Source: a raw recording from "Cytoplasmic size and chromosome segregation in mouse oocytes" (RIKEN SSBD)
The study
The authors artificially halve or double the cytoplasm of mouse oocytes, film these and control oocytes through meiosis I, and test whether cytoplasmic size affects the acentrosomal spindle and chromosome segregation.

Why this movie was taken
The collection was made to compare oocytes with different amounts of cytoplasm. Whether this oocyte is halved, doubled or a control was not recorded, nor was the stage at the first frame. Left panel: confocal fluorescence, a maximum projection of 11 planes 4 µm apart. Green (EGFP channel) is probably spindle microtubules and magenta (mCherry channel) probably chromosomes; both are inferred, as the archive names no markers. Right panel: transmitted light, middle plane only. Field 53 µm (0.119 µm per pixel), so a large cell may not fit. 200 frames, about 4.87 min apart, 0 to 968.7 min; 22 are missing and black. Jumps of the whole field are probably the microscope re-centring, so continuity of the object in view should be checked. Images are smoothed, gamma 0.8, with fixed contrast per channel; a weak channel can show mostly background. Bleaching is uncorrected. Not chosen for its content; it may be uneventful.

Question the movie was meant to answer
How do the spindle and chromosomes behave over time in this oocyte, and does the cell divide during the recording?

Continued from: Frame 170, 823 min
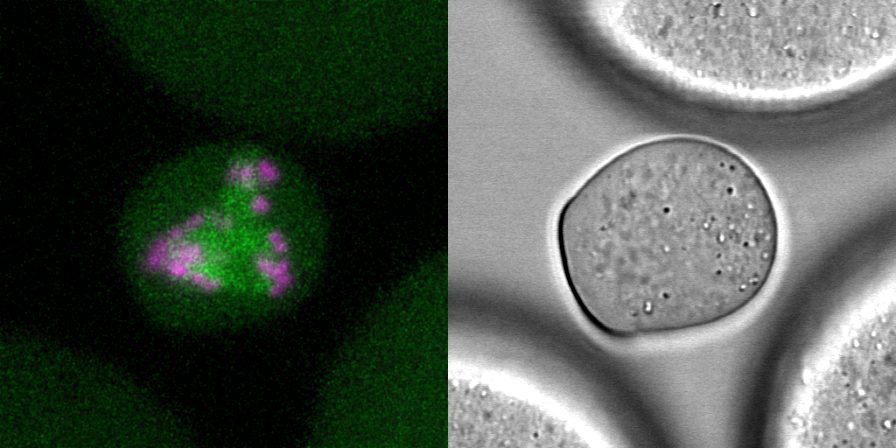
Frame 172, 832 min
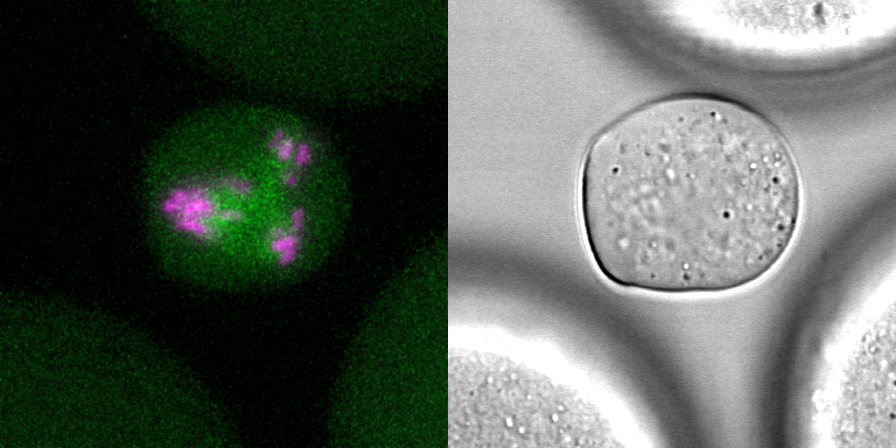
The small cell is still stalled in its prometaphase-like state, but the chromosomes facing the cortical bulge have drawn into a tighter cluster. At 823 min they formed an open V about 8–9 µm across. By 832 min most sit in a clump about 6 µm wide, with a few fainter bodies trailing toward the cell centre. If real, this could reflect poleward pulling into one corner of the three-cornered spindle. A tilted view is at least as likely, because the granules in the focal plane changed again as the cell rolled.

The three groups stay about 10–13 µm apart and microtubules still fill the space between them, so this does not look like anaphase. Chromosomes and bulge swung back together by about 10–15°, reversing the turn of the previous ten minutes, so the cell rocks as one body and their alignment persists, with chromatin still only 2–3 µm beneath the surface. One shoulder has flattened while the other remains sharp, with no ingression. That fits a polarized cortex better than a cleavage furrow.

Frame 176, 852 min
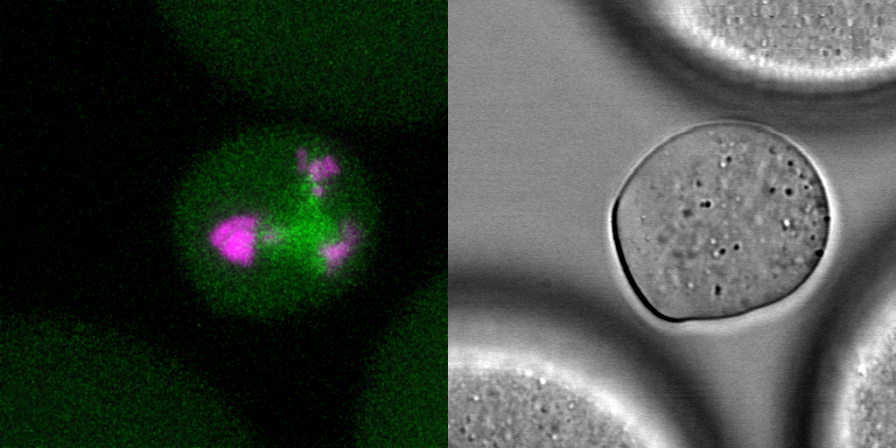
The small cell has packed the chromosomes facing its bulge into one dense mass, so the tightening seen at 832 min, which I thought could as easily be tilt, now looks mostly real. Separate bodies fused visually into a wedge by 842 min and a brighter, smoother block about 6 µm wide by 852 min, while most bodies trailing toward the cell centre disappeared, probably drawn into it. Microtubules meanwhile narrowed to a branched bundle joining the three groups, brightest between the two smaller ones.

Collection of chromosomes at three corners with microtubules between them could be an abnormal, unequal tripolar anaphase, so my firm statement that this was not anaphase was too strong. However, the groups remain about 10–13 µm apart, so spindle elongation is not shown. Non-anaphase clumping in a failing cell is also possible.

The chromosome triangle and bulge turned together again by 10–15°. The bulge's shoulders persist, but no furrow advances between the groups.

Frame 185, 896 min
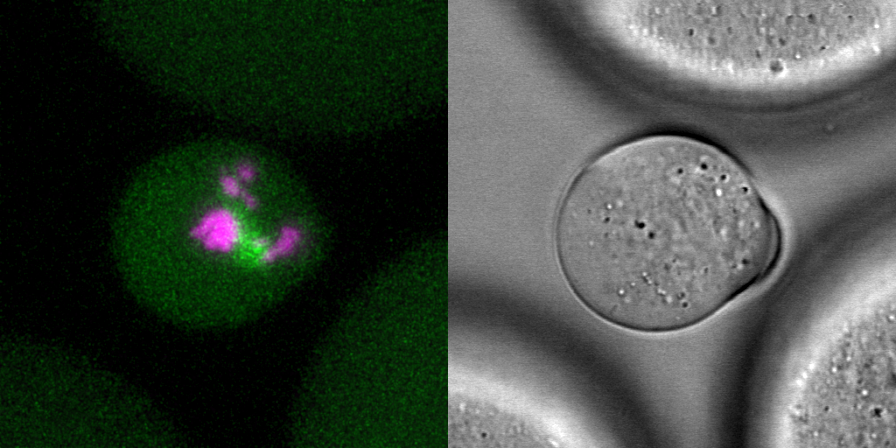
The small cell has changed its cortical polarity: the old bulge has relaxed and a new one has formed opposite it, over one of the smaller chromosome groups. The large chromosome mass drew away from the old bulge steadily from 866 min, its centre going from about 7 to 12–13 µm from that surface. The bulge softened only later and was gone by 896 min. The opposite cortex was slightly pointed by 886 min, while the old bulge remained, so this is not one bulge rolling round. By 896 min it is a sharp-shouldered cap. This order fits chromatin maintaining contractile cortex locally, probably by Ran-GTP, although rolling may exaggerate the inward movement.

Microtubules now concentrate between the mass and the capped group, resembling a short spindle or midzone. Yet these groups have approached, from about 12 to 8 µm, weakening the tripolar anaphase I suggested at 852 min; tilt or spindle collapse could explain it. The cap may be an attempted polar body, but no furrow isolates chromatin.

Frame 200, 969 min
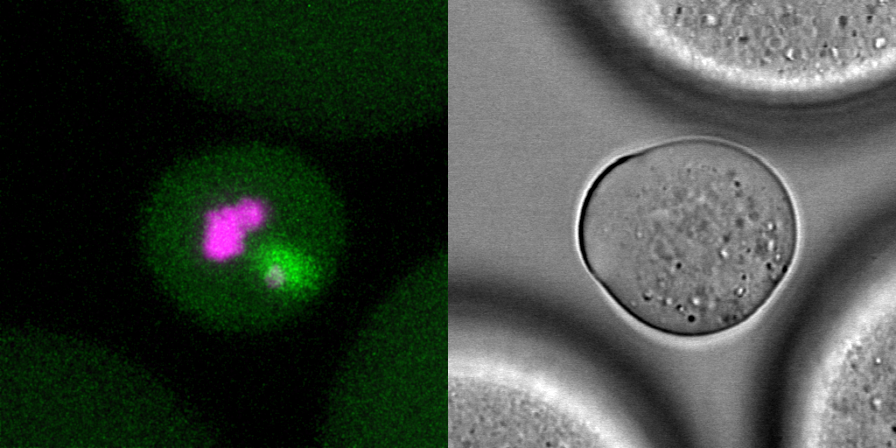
The small cell has not divided: its three chromosome groups have merged into one compact mass, and its microtubules now lie apart from it. The nearer group had mostly fused with the large mass by 920 min and the capped group by 935 min, leaving a smooth, lobed block about 10 µm long. This reversal argues against the tripolar anaphase I suggested at 852 min. Spindle microtubules dwindled until about 910 min, then gathered again from 915 to 920 min in a new patch near the cortex, around one faint body, probably a stray chromosome. Lost kinetochore attachment could explain this, with clumping from abortive meiotic exit or degeneration; no nuclear envelope is evident.

The cap did not advance steadily. It protruded sharply at 901 min, flattened by 915 min, sharpened again at 920 min and then broadened without pinching off a polar body, which suggests bouts of cortical contraction. From 925 min a bulge appears at successive positions around the surface, ending opposite the microtubule patch. It is probably the same cap moving, but it travelled about 180° while the chromosomes and microtubules turned about 90°, so rolling explains only part and the contractile domain probably shifted along the cortex. It slipped mainly before 935 min; afterwards both turned together.

The recording thus ends without division here; the tracked oocyte divided at 584–677 min, and its final state went unseen.

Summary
This mouse oocyte completed meiosis I by building a spindle without centrosomes, aligning paired homologues and extruding one set into a polar body. Microtubule patches stood at the nuclear margin from 19–24 min, and the nucleus broke down between 68 and 73 min. Microtubules then formed a ball around scattered bivalents, probably through organizing centres and chromatin-driven nucleation, and the ball lengthened into a bipolar spindle by 195 min. Bivalents gathered near its middle, loosened along it at 287–346 min, regrouped by 355 min and held a lasting equatorial band from about 420 min. Over this time the spindle came from about 23 to 13 µm of the visible cortex, consistent with slow migration, though rolling prevents proof. Homologues separated at 579–584 min, presumably after APC/C and separase activation, and elongation levelled off near 28 µm by 613 min. The midzone narrowed, and its microtubule bridge was gone by 677 min. The retained chromosomes stayed condensed, and a second spindle had formed by 701–711 min.

The oocyte left view after 720 min. From 730 min the tracking followed a small cell, already separate before this oocyte divided and probably a neighbouring oocyte's polar body, with an irregular, three-cornered spindle. Its chromosomes clumped into one mass by 935 min, and it did not divide.

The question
The movie answers this partly. For the tracked oocyte, division into oocyte and polar body is clear: the frames show an undivided band at 506–565 min, separated sets from 584 min, the narrowing neck at 594–657 min and loss of the microtubule bridge by 677 min. Membrane abscission itself was not resolved. Nuclear breakdown to anaphase took about 8.5 h, against about 6.7 h in one companion oocyte, so a single timing says little about alignment efficiency. Segregation accuracy remains unknown, because chromosomes cannot be counted in projection and a stray chromatin body appeared at 633–657 min. Metaphase II arrest was not shown. Frames after 730 min concern another cell, and a single oocyte of unrecorded size cannot test the effect of cytoplasmic volume.

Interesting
1. A 2–3 µm chromatin body lay progressively farther from the retained set after anaphase, reaching 15–16 µm in projection. It could be a lost chromosome, a fragment or a marker aggregate. I am confident it was separate, but not of its identity. Kinetochore labelling, full-depth imaging and chromosome counts at metaphase II would test this.

2. The small cell's cortical bulge faced its nearest chromosomes, relaxed after they withdrew (from about 867 to 896 min), and a new cap formed over another group. Chromatin may maintain a local contractile cortex, perhaps through Ran-GTP; chromatin does induce an actomyosin cap in mouse eggs (PMC3179692). I am moderately confident of the order, less of the cause, since the cell rolled. The cap also waxed and waned, then travelled farther round the cell than the chromosomes did at 920–935 min, so chromatin position alone does not fix it. F-actin and myosin imaging, with dominant-negative Ran, would test it.

3. That cell's chromosomes gathered at three corners, then fused, and its microtubules ended up apart from them. Its size fits a polar body, and a polar body followed from its birth in a companion recording also kept condensed chromosomes and rebuilt a spindle. That spindle became bipolar with most chromosomes near its equator, so scarce cytoplasm alone does not explain three corners; degeneration or poor pole focusing are other possibilities. Confidence in the cause is low. Tracking such cells from their origin, with pole, kinetochore and cyclin B markers, would help.

